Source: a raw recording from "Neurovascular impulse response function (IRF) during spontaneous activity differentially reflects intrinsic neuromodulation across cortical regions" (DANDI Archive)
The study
The authors use widefield imaging of dorsal cortex in awake, head-fixed mice to ask how spontaneous population neuronal activity, haemodynamics and release of norepinephrine or acetylcholine relate, while tracking pupil, whisking and body movement as arousal measures.

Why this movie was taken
It is one of many resting-state recordings, not chosen for its content and possibly uneventful. No stimulus is given. Female Thy1-jRGECO1a mouse with a cannula; window over one hemisphere, anterior up (picture may be rotated or mirrored). The same field is shown three times: left, neuronal calcium (jRGECO1a); middle, norepinephrine (GRAB-NE); right, total haemoglobin (blood volume, from reflectance). Brighter means above that pixel's clip median, darker below, so steady levels are invisible. Single cells are not resolved. Fluorescence was corrected for haemoglobin absorption, but vessel artefacts can remain; motion and bleaching were not corrected for this clip. It covers 54 s of a 10 min recording, 181 frames 0.3 s apart; in the middle and right panels every second frame is interpolated. Contrast is specific to this movie; spatial scale not recorded. Pupil: 30-39% of eye diameter (recording median 40).

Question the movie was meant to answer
How do spontaneous calcium, norepinephrine and blood volume vary over space and time, and does the coupling between neuronal activity and haemodynamics depend on neuromodulation?

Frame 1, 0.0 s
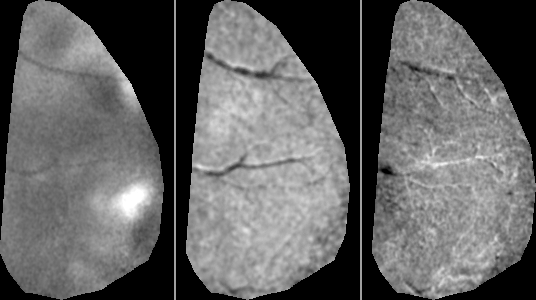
The mouse's dorsal cortex is running on its own activity: pyramidal neurons in a patch of posterolateral cortex are firing together while most of the hemisphere stays near its usual level. jRGECO1a, carried mainly by excitatory projection neurons under Thy1, reports this as a strong calcium rise there. The patch has a weaker medial shoulder, and a smaller rise sits at the anterolateral edge. If the straight edge lies along the midline, the patch may be barrel cortex, perhaps driven by whisking: whisker motion in these first 2 s is above the recording's median (0.10 against 0.06), though a 2 s mean cannot tie it to this burst.

Normally, active neurons and their interneuron and astrocyte partners relax arterioles, so blood volume rises about a second later. Locus coeruleus axons spread norepinephrine across the cortex with arousal; it can alter neuronal excitability and also constrict vessels, so it could change how faithfully blood follows firing.

GRAB-NE shows no matching hotspot and is rather even outside the large vessels, whose dark lines probably include residual absorption or motion artefact. Total haemoglobin is above median along fine branching surface vessels, perhaps dilated arterioles, and below it near the midline, with no clear focus under the active patch. That fits a response yet to arrive, or weak local coupling; later frames can separate these. The pupil is close to its recording median and body movement is a little raised, so the mouse is probably quietly awake with small movements.

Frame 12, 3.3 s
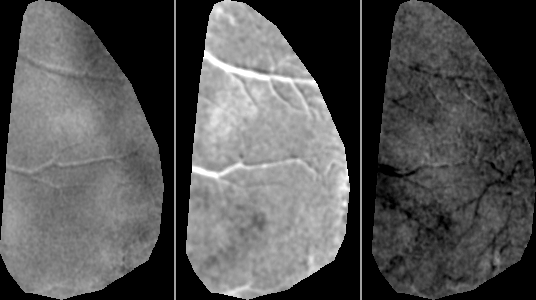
Pyramidal populations hand activity from one region to another and then recruit nearly the whole hemisphere, just as blood drains from it. The posterolateral calcium burst fades within 0.6 s while the lateral edge fires strongly, with a weaker frontal patch. Activity returns as small posterolateral and anterolateral foci, then builds from 2.1 s until more than 90% of the cortex is over 1% above its median at 2.7-3.0 s, and subsides by 3.3 s. This could accompany a movement or a brief arousal.

Total haemoglobin rises modestly by 1.8 s, mainly around the central vessel's medial branches and not under the first patch. That favours weak or masked local coupling, though overlapping bursts blur any one response. Between 2.4 and 3.3 s blood volume falls nearly everywhere, and posterolateral branches darken most. Because the broad calcium rise coincides with this fall, residual haemoglobin correction may exaggerate it; a dilation answering it would come later.

GRAB-NE is still low at 3.0 s, when blood has already fallen by about 1.2 µM, and brightens only afterwards. Norepinephrine is therefore unlikely to have started the drain; body movement displacing venous blood or shifting the brain could contribute. The norepinephrine panel's bright vessels and its posteromedial dip over the low-blood area probably reflect motion or imperfect haemoglobin correction, so release remains unproven.

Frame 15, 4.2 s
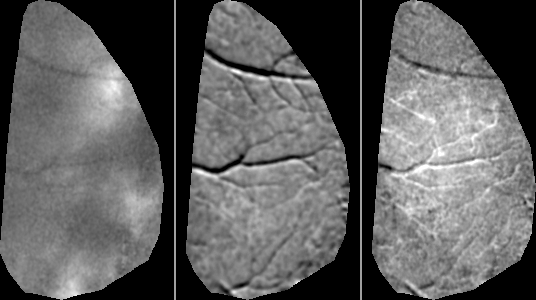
Pyramidal populations move from hemisphere-wide activity to separate foci as blood floods back. Calcium is still broadly raised at 3.6 s, with a central patch and a lateral spot, then the posterior edge lights up. By 4.2 s the strongest burst is anterolateral, with lateral and posterior foci and low activity between them. Possibly these are linked sensorimotor and posterior sensory areas, with movement a plausible driver.

Blood volume reaches its low at 3.6 s, then gains almost 2 µM across the hemisphere within 0.6 s, with many fine branches above median. This comes about a second after the broad 2.7-3.0 s firing, so widespread arteriolar dilation answering that event may contribute. The rebound is very fast for dilation alone, so venous blood returning after a movement could add to it. It is too early to be the new foci's own response.

GRAB-NE peaks at 3.6 s, about 2.7% above median and strongest anteromedially, then drops near median by 4.2 s. Norepinephrine reuptake and sensor unbinding usually take longer, and the peak mirrors the blood minimum, so imperfect haemoglobin correction fits better than release. Large vessels flip from bright to dark with paired edges, indicating added brain displacement.

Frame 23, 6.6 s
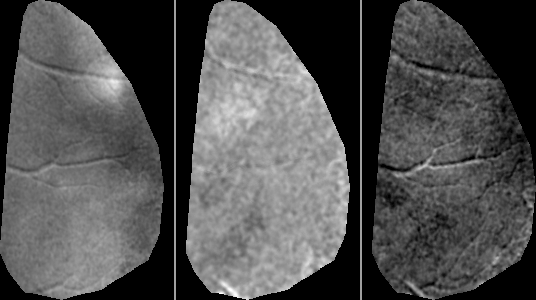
Pyramidal populations keep re-igniting the same lateral territories while blood volume drains across the hemisphere. The anterolateral and lateral calcium foci persist to 4.5 s, then give way at 5.1 s to a compact posterolateral burst. Both territories return, peaking together at 6.3 s; by 6.6 s only the anterolateral one remains. This repetition suggests recurring sensorimotor activity, perhaps driven by whisking or movement.

Total haemoglobin falls over about 2 s, earlier in lateral and anterior tissue than around the central vessel, then drops sharply by 6.6 s. The anterolateral tissue that fired at 4.2 s nevertheless gains about 0.5 µM relative to the hemisphere between 4.8 and 5.4 s, a possible delayed dilation. The lateral focus gains nothing, so coupling there is weak or masked by the global fall. The gradual phase fits arterioles relaxing back from the rebound or constricting.

GRAB-NE rises to about 1% above its median at 4.8-5.4 s, returns near median at 6.0 s and brightens again at 6.6 s, most anteromedially. The first rise precedes the steep drain, so norepinephrine could add to it. However, paired vessel edges return with the final drop, so movement and residual haemoglobin absorption remain plausible.

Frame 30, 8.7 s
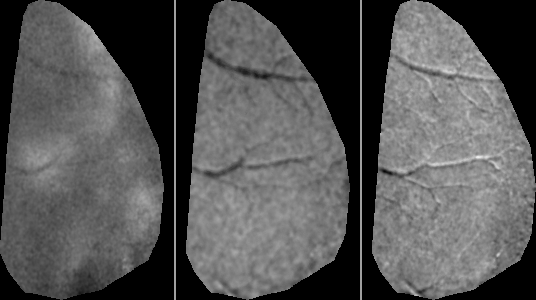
A lateral pyramidal population fires the strongest calcium burst so far, then goes quiet, and its arterioles may answer briefly. The burst begins weakly at 6.9 s and is intense at 7.2 s, alongside an anteromedial patch. By 7.8 s activity has spread into a weaker diagonal band, and at 8.1 s the burst site lies well below median with a raised medial rim, while the anterolateral edge lights up. Recruited inhibitory interneurons, adaptation or lost input could explain this trough. Calcium dips broadly at 8.4 s before a medial patch and weak lateral activity return at 8.7 s.

Blood volume recovers across the hemisphere, with posterior tissue leading at 7.8 s and fine anterior branches following. The recovery is under way by 7.2 s, too early to be caused by that burst alone. Between 7.2 and 7.8 s, however, the lateral burst site gains about 1.1 µM, more than twice the hemisphere's average gain, and the excess is already shrinking at 8.4 s. A short local dilation riding on the general recovery fits, although this tissue had begun to catch up before the burst.

GRAB-NE falls as the recovery starts, rises again at 7.8 s and dips at 8.4 s, so it does not simply mirror blood. Waning norepinephrine could release vessels from constriction at first, but darkening along vessels also suggests residual haemoglobin absorption.

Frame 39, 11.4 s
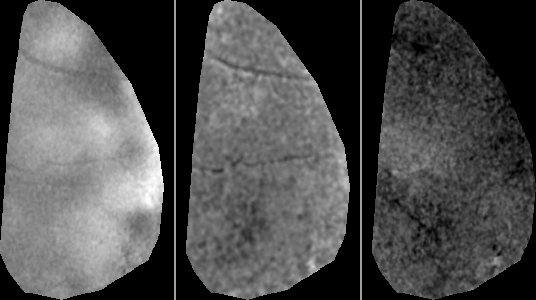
Pyramidal populations shift from sparse, alternating bursts to hemisphere-wide activation, while blood volume drains almost as low as at 3.6 s. Calcium flares posterolaterally at 9.0 s, is mostly low at 9.6 s, then peaks in a medial patch with an anterolateral band at 10.2 s. The posterolateral site fires again at 10.8 s, and by 11.4 s calcium is raised almost everywhere, strongest along the lateral edge. Such broad recruitment could accompany movement or rising arousal.

Total haemoglobin peaks around 9.0-9.6 s, with surface branches bright, and then falls, so the drain precedes the broad calcium rise. Medial tissue loses least, just where neurons burst at 10.2 s, and its excess over the hemisphere grows from 0.4 µM then to 0.7 µM at 11.4 s. A local dilation may be offsetting the global fall there, although this tissue was already somewhat blood-rich before the burst.

GRAB-NE brightens modestly by 10.8 s, after the fall began, so norepinephrine could deepen constriction but probably did not start it. Its posteromedial dip over blood-poor tissue at 11.4 s may be overcorrection for haemoglobin.

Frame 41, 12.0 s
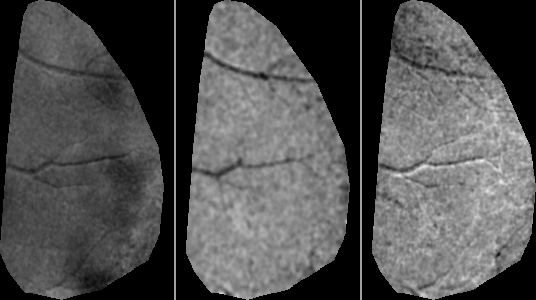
Pyramidal populations fall silent together just as blood refills the cortex. Within 0.3 s the hemisphere-wide calcium rise has mostly collapsed, and the lateral territory that was most active becomes the deepest trough; by 12.0 s calcium is below median nearly everywhere, with further lows posteriorly. This resembles the end of a synchronized population event, probably through inhibition, adaptation or lost input, although a brain shift and the blood correction could exaggerate the drop.

Total haemoglobin rebounds between 11.4 and 12.0 s (11.7 s is interpolated). Fine lateral branches, near the strongest preceding calcium, brighten most, which fits arteriolar dilation following that activity. However, the frontal pole stays blood-poor despite its earlier activity, and paired edges along the central vessel indicate displacement, so fast refilling after movement is also plausible.

GRAB-NE becomes nearly even. Its posteromedial dip disappears as blood returns, strengthening the case that the dip was a correction error; no clear norepinephrine surge accompanies the refill.

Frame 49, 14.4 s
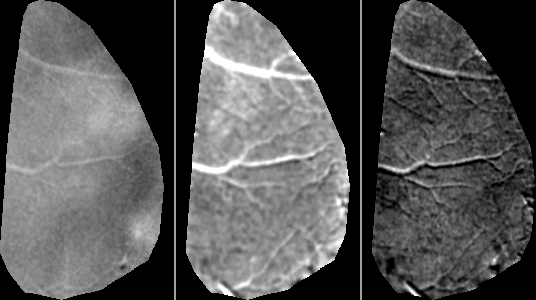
Blood floods the cortex after the hemisphere-wide burst, while the mouse is moving, and then drains again. Blood volume keeps rising after 12.0 s, first along tortuous lateral branches, then by 13.2 s at the medial end of the central vessel. This lateral-to-medial order suggests arteries fill before a draining vein. The refill began within 0.6 s of the broad 11.4 s activity, so dilation answering it is plausible. However, body movement and whisking in 12-14 s are the highest so far (4.9 mV and 0.19, against recording medians of 1.8 and 0.06), and in awake mice such fidgets drive much of the spontaneous blood signal [PMC8802326]. The refill may therefore answer the burst, the movement or both.

Pyramidal populations recover meanwhile: a posterolateral focus fires strongly at 12.9 s, a chain of lateral foci joins at 13.2-13.5 s, and activity shifts anterolaterally as a trough remains between the two territories at 14.4 s.

Blood volume then falls across the hemisphere despite this renewed firing. GRAB-NE dips below its median at 12.6 s as blood nears its peak, recovers by 13.2 s and rises to 14.4 s, most anteromedially, so norepinephrine could be constricting vessels and masking local dilation. However, bright vessels and strong paired edges at 14.4 s suggest that displacement and residual haemoglobin absorption contribute.

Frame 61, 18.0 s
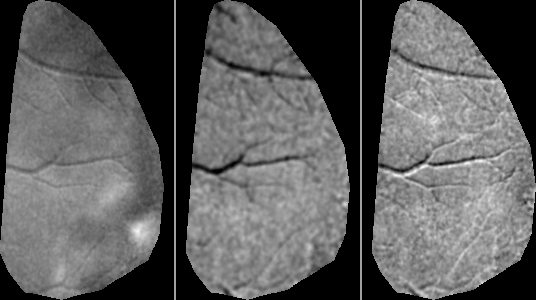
Arterioles now seem to answer a local burst. Pyramidal populations fire along the lateral edge and posteriorly, peak in a lateral focus at 16.2-16.8 s, then fall quiet almost everywhere at 17.4 s, with deep frontal and posterolateral troughs; lateral and posterolateral foci return by 18.0 s. At 17.4 s total haemoglobin is higher at the earlier lateral focus than around it, about a second after that firing. This is the clearest local match so far, so my "weak or masked" coupling now looks more like masked.

Blood volume partly recovers by 15.0 s, reaches a posteromedial low at 16.2-16.8 s and refills across the hemisphere by 18.0 s. Vessel edges are faint during the low, so real constriction or drainage is likelier than displacement; they return with the refill.

GRAB-NE keeps an anteromedial patch from 16.2 to 17.4 s, possibly local norepinephrine. Its posterior dip again follows low blood, favouring correction error.

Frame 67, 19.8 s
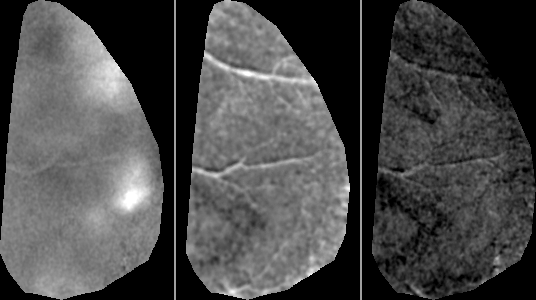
Arterioles appear to reverse from dilated to narrowed, draining the cortex despite renewed pyramidal firing. Tortuous anteromedial branches are blood-rich at 18.0 s, the central vessel brightens at 18.6-19.2 s, and the same branches are among the darkest structures by 19.8 s. This arteries-first order supports real vessel tone changes, probably with the central vessel as a vein, although paired edges leave some room for displacement.

Posterolateral pyramidal neurons keep firing until 18.6 s, and activity spreads frontally and centrally by 18.9 s. The lateral edge, active at 18.3 s, becomes a trough at 19.2-19.5 s, then bursts strongly by 19.8 s with an anterolateral partner. Such quick rebound suggests brief inhibition or lost input. Blood falls after the 18.9 s spread, so a hemisphere-wide influence overrides any dilation that this activity evoked.

GRAB-NE is lowest near peak blood at 18.6 s and already higher at 19.2 s, before the steep drain. Norepinephrine could drive constriction, but bright vessels and the recurring posteromedial dip keep haemoglobin correction error likely.

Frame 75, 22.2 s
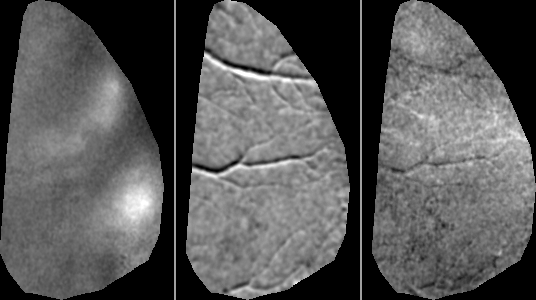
Arterioles appear to answer a regional pyramidal burst, so blood now returns to the cortex unevenly. After the 19.8 s foci collapse, pyramidal populations rebuild activity along the lateral edge and frontally by 20.7 s, and at 21.0 s fire strongly at the lateral edge with broad anterior and medial recruitment, while the posterior edge stays low. By 21.3 s the lateral territory is a trough; at 22.2 s posterolateral neurons burst alongside an oblique anterolateral band.

Total haemoglobin recovers partly by 21.0 s, too early for that burst but possibly following the 19.8 s foci, and sags again at 21.6 s. By 22.2 s it is highest in lateral and central tissue, anteromedial branches brighten and the frontal pole refills late, while the less active posteromedial cortex lags. Relative to the hemisphere's average, this blood pattern closely copies the calcium pattern of 1.2 s earlier, which strongly favours local coupling that the general swings had been masking.

GRAB-NE is near its median at 21.6 s and about 0.9% higher by 22.2 s, rising together with blood. Waning norepinephrine therefore cannot explain this refill, although strong paired edges at 21.6 s and reversed ones at 22.2 s show that displacement contributes.

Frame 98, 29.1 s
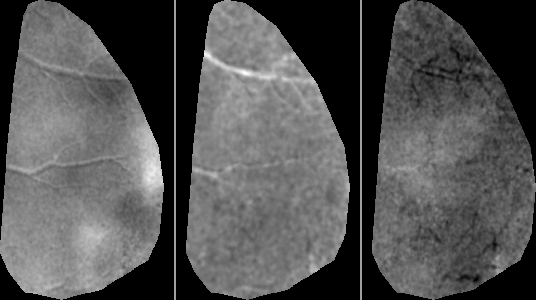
Arterioles now give their clearest local answer to pyramidal firing. A medial population, flanked by a posterolateral focus, bursts strongly at 26.4 s; total haemoglobin is already high in that medial tissue at 27.0 s and highest by 27.6 s, about 1.4 µM above the hemisphere's average, while the frontal pole is blood-poor. The lag of roughly a second and matching territory fit neurovascular dilation. Paired central-vessel edges show displacement, which would not easily produce such a diffuse rise. Body movement and whisking are raised during 26-28 s (4.1 mV and 0.19), so the medial burst may be movement-related, perhaps in hindlimb or trunk cortex.

Before this, activity alternates between anterolateral cortex (23.4 and 25.5-25.8 s) and the lateral edge (24.6 s), where the adjacent posterolateral tissue is deeply quiet, possibly through surround inhibition. Blood follows some of this: the anterolateral site becomes relatively blood-rich by 24.6 s, and the quiet posterolateral tissue relatively blood-poor by 25.8 s, each about a second later. The lateral edge gains nothing, so responses remain selective.

By 29.1 s anterior and posterolateral branches have darkened, probably narrowing, and only medial tissue retains extra blood, although the lateral edge is active again. GRAB-NE fluctuates rather than drifts, low at 25.2 s and high at 27.0 and 28.2 s. Norepinephrine release with movement is possible, but bright vessels shared with the calcium signal at 29.1 s suggest residual absorption or motion.

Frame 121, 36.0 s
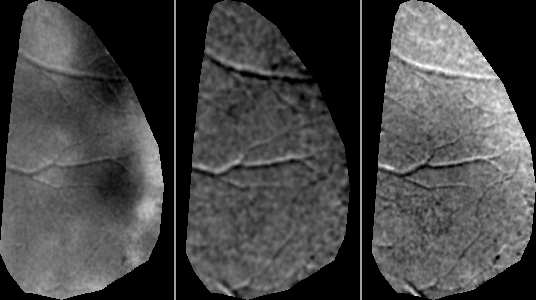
Neurovascular coupling now shows regionally in both directions: arterioles probably dilate near active pyramidal populations and relax back where firing drops. At 30.3 s the lateral edge bursts intensely with broad anterior, medial and posterior recruitment. It collapses within 0.3 s, is deeply quiet at 30.9 s, fires again at 31.2 s and is a trough at 32.4 s. Blood volume climbs slowly and evenly from before this burst to a modest peak at 32.4 s with no lateral focus, so a response to it is uncertain; paired vessel edges add displacement.

Anterolateral neurons then fire at 32.4-33.6 s beside a deep central trough. By 34.8 s total haemoglobin is about 1 µM above the hemisphere's average anterolaterally and low centrally, matching that pattern with little edge artefact. New lateral and frontal firing from 34.8 s, strongest at 35.4 s, is likewise followed by blood-rich lateral and frontal tissue at 36.0 s.

GRAB-NE declines from 33.6 to 36.0 s, most anteriorly, so waning norepinephrine may permit dilation. This dimming lies over blood-rich tissue, so my overcorrection explanation cannot cover every dip; residual absorption remains possible.

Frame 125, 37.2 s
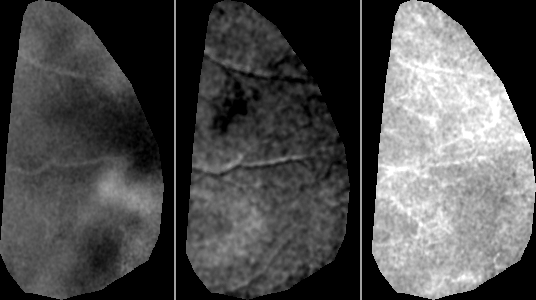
Arterioles dilate in a wave that starts in recently active cortex and then recruits the rest of the hemisphere. Tortuous anterolateral branches fill first, by 36.6 s, while pyramidal neurons there are deeply quiet. That fits a delayed answer to the lateral and frontal firing at 34.8-36.0 s. Medial populations brighten broadly at 36.3 s beside a strong posterolateral-edge focus, and medial and posteromedial tissue becomes blood-rich by 37.2 s, about a second later. The central vessel brightens last, supporting its role as a vein. Its edges reverse at 36.6 s, indicating displacement, but the branches fill without such pairing.

Calcium is mostly low by 36.9 s before lateral tissue just behind the central vessel bursts at 37.2 s. This area, a trough at 36.0 s, is still relatively blood-poor, so its response should come later.

GRAB-NE dims in an anteromedial patch but brightens slightly posteromedially, although blood rises in both. Locally waning norepinephrine could aid anterior dilation, but regionally uneven haemoglobin correction remains plausible.

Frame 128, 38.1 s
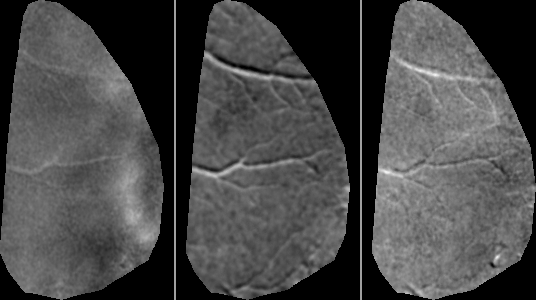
Arterioles are probably narrowing back, ending the wave of dilation and letting the cortex drain while pyramidal populations keep firing. Total haemoglobin drops across the hemisphere by 37.8 s. The tortuous anterior branches lose their extra blood first, while the anterior vessel and the medial end of the central vessel stay bright, as expected if veins empty last. Paired edges return along the central vessel, so displacement exaggerates the drop.

The lateral calcium burst of 37.2 s vanishes within 0.3 s, leaving a trough at the lateral edge. Calcium rises broadly in medial cortex while a compact posterolateral-edge focus fires, and by 38.1 s a lateral arc and an anterolateral patch have joined in. The extra blood I expected behind the central vessel is not visible 0.9 s after that burst; it may be late or masked by the global fall.

GRAB-NE's anteromedial dip and posteromedial brightening fade as blood drains, favouring uneven haemoglobin correction over local norepinephrine changes. Its rise by 38.1 s follows the fall, so norepinephrine probably did not start it.

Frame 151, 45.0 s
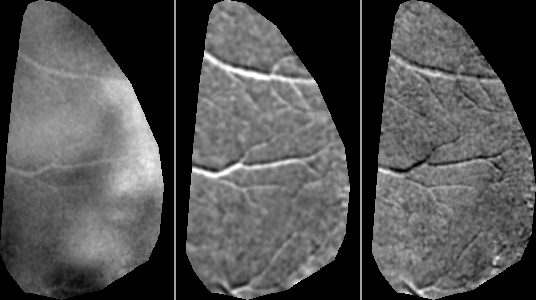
Arterioles probably dilate again after a deep drain, but the refill is brief. Pyramidal populations are broadly active at 38.7 s, fall into a deep posterior and lateral trough at 39.0 s, and then rise in medial and posterior cortex at 39.6-39.9 s. Total haemoglobin is lowest at 39.6 s, with fine branches dark. By 40.8 s medial, posterior and lateral tissue has refilled and the frontal pole lags, again matching the earlier firing by region. The extra blood is gone by 42.0 s; blood then stays near median until about 43.5 s and makes a smaller rise to 44.4 s.

Pyramidal populations activate broadly at 41.4-41.7 s, strongest at the lateral edge, yet hemisphere-wide blood does not rise in the next second. The edge fires again at 42.3 s and is a deep trough at 42.6 s beside an intense central focus, perhaps through surround inhibition, but no clear central blood rise appears at 43.8 s. By 45.0 s blood has fallen while the lateral edge fires again.

GRAB-NE peaks at 39.0 s during the drain but is already below its median when blood is lowest. It sinks further to 42.6-43.2 s while blood stays near median, then rises together with blood to 44.4 s. Norepinephrine therefore does not consistently oppose blood here, and neither constriction nor a fixed haemoglobin error explains the whole swing. Paired edges at 42.6 s also show displacement.

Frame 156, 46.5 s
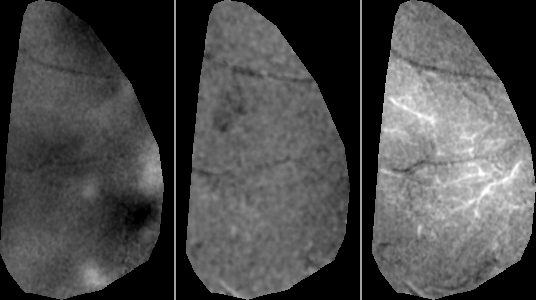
Arterioles now begin to dilate after a sweep of pyramidal firing across the hemisphere. The lateral-edge burst broadens at 45.3 s, strongest anterolaterally with a separate lateral focus. After a partial collapse, calcium peaks in lateral-central cortex at 45.9 s and in medial and posterior patches at 46.2 s, leaving a lateral trough. This lateral-to-medial order resembles a travelling wave, though foci igniting in sequence could look the same. By 46.5 s most neurons are quiet, with only small lateral and posterior-edge foci.

Total haemoglobin is lowest at 45.6 s, lightens laterally by 46.2 s, then rises along a lateral artery-like vessel and anteromedial branches (the 46.5 s value is interpolated). The lag of about a second fits dilation answering the 45.0-45.3 s firing. The less active frontal pole lags, and the central vessel stays dark, as a vein filling late would.

GRAB-NE flattens without a surge. Its posterior dip at 45.6 s again overlies blood-poor tissue, favouring correction error there; a small anteromedial dip at 46.5 s is ambiguous.

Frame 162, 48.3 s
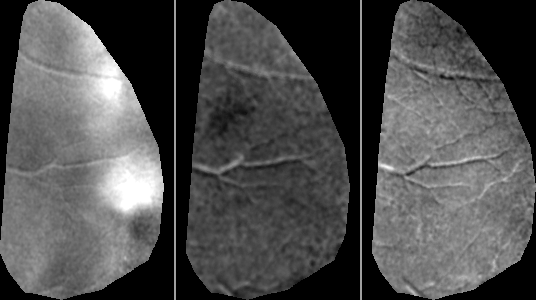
Arterioles probably complete a brief dilation and relax back after pyramidal firing lapses. Total haemoglobin peaks at 46.8 s, strongest along lateral and anteromedial branches, within two seconds of the lateral-to-medial sweep. Lateral neurons are by then deeply silent, probably through inhibition or lost input, and blood drains to near median by 48.0 s. The frontal pole, quiet from 47.1 to 48.0 s, ends blood-poorest, again matching firing by region. The central vessel stays bright as branches fade, as a vein emptying late would, although paired edges indicate displacement.

Pyramidal activity meanwhile builds posteriorly by 47.7 s, reaches anterior-central cortex at 48.0 s, then erupts laterally and anterolaterally at 48.3 s with broad recruitment. Any blood response should come later.

GRAB-NE falls by about 1% between 46.8 and 48.0 s, together with blood, so a norepinephrine surge is unlikely to have driven this drain. Its anteromedial dip weakens but outlasts the local blood excess, so simple haemoglobin overcorrection explains it less well than I suggested at 38.1 s; locally waning norepinephrine remains possible.

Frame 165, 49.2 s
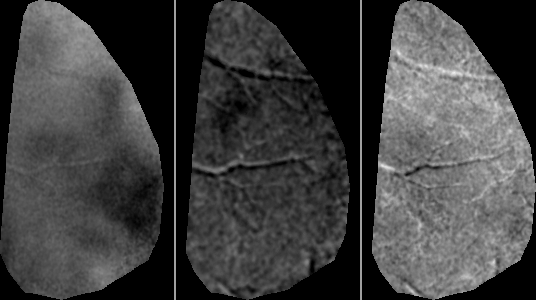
Arterioles probably dilate in answer to the 48.3 s burst, refilling the frontal cortex as its neurons fall quiet. The intense lateral focus collapses within 0.3 s, while weaker anterolateral and frontal firing lasts to 48.6 s. Anterolateral cortex is then a deep trough at 48.9 s beside a brief lateral-edge focus, and by 49.2 s the lateral burst site is itself deeply quiet. Inhibition, adaptation or lost input could silence these territories in turn.

Total haemoglobin rises between 48.6 and 49.2 s (48.9 s is interpolated), most strikingly in the previously blood-poor frontal pole and anterior branches, within a second of activity there. The stronger lateral burst gains no matching focus, so the response does not simply scale with calcium, or is still developing.

GRAB-NE dims as blood rises, including anteromedially, so waning norepinephrine may permit dilation. However, the anterior vessel flips from bright to dark in GRAB-NE while brightening in haemoglobin, and the central vessel's paired edges reverse, so residual absorption and displacement contribute.

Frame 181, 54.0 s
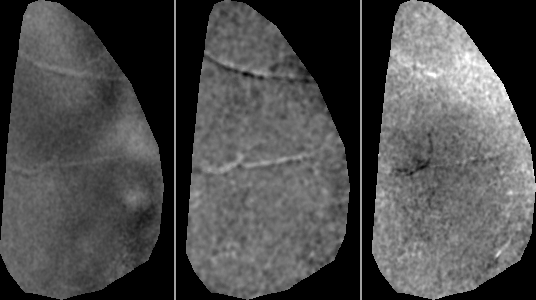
Arterioles probably dilate selectively in frontal and anterolateral cortex, while central-medial vessels stay narrowed. The clip thus ends with uneven blood volume that resembles the preceding neuronal pattern. The hemisphere's average blood volume changes little until 51.6 s, but it falls around a dark branching tree at the central vessel's medial end and stays lowest there. This early, persistent darkening weakens my assignment of that whole vessel as a vein.

Pyramidal neurons at the lateral edge fire intense bursts again and again, at 49.5, 50.7, 51.3 and 52.2 s, with frontal partners and quiet gaps between. By 51.6 s the edge is a trough between anterolateral and posterolateral foci, and at 52.5 s anterior, lateral and posterior cortex is active around a quiet centre. Anterolateral blood jumps by 52.2 s, about a second after the broad lateral and anterior burst of 51.3 s, and is highest at 53.4-54.0 s, fitting delayed dilation. However, the compact posterolateral burst of 53.1 s has no broad matching blood rise yet.

GRAB-NE dims during the refill, then returns to a fairly even level by 54.0 s. Norepinephrine may adjust overall tone, but this evenness suggests that local activity shapes the regional blood pattern; paired edges at 52.2 s show displacement, which is weaker by the end.

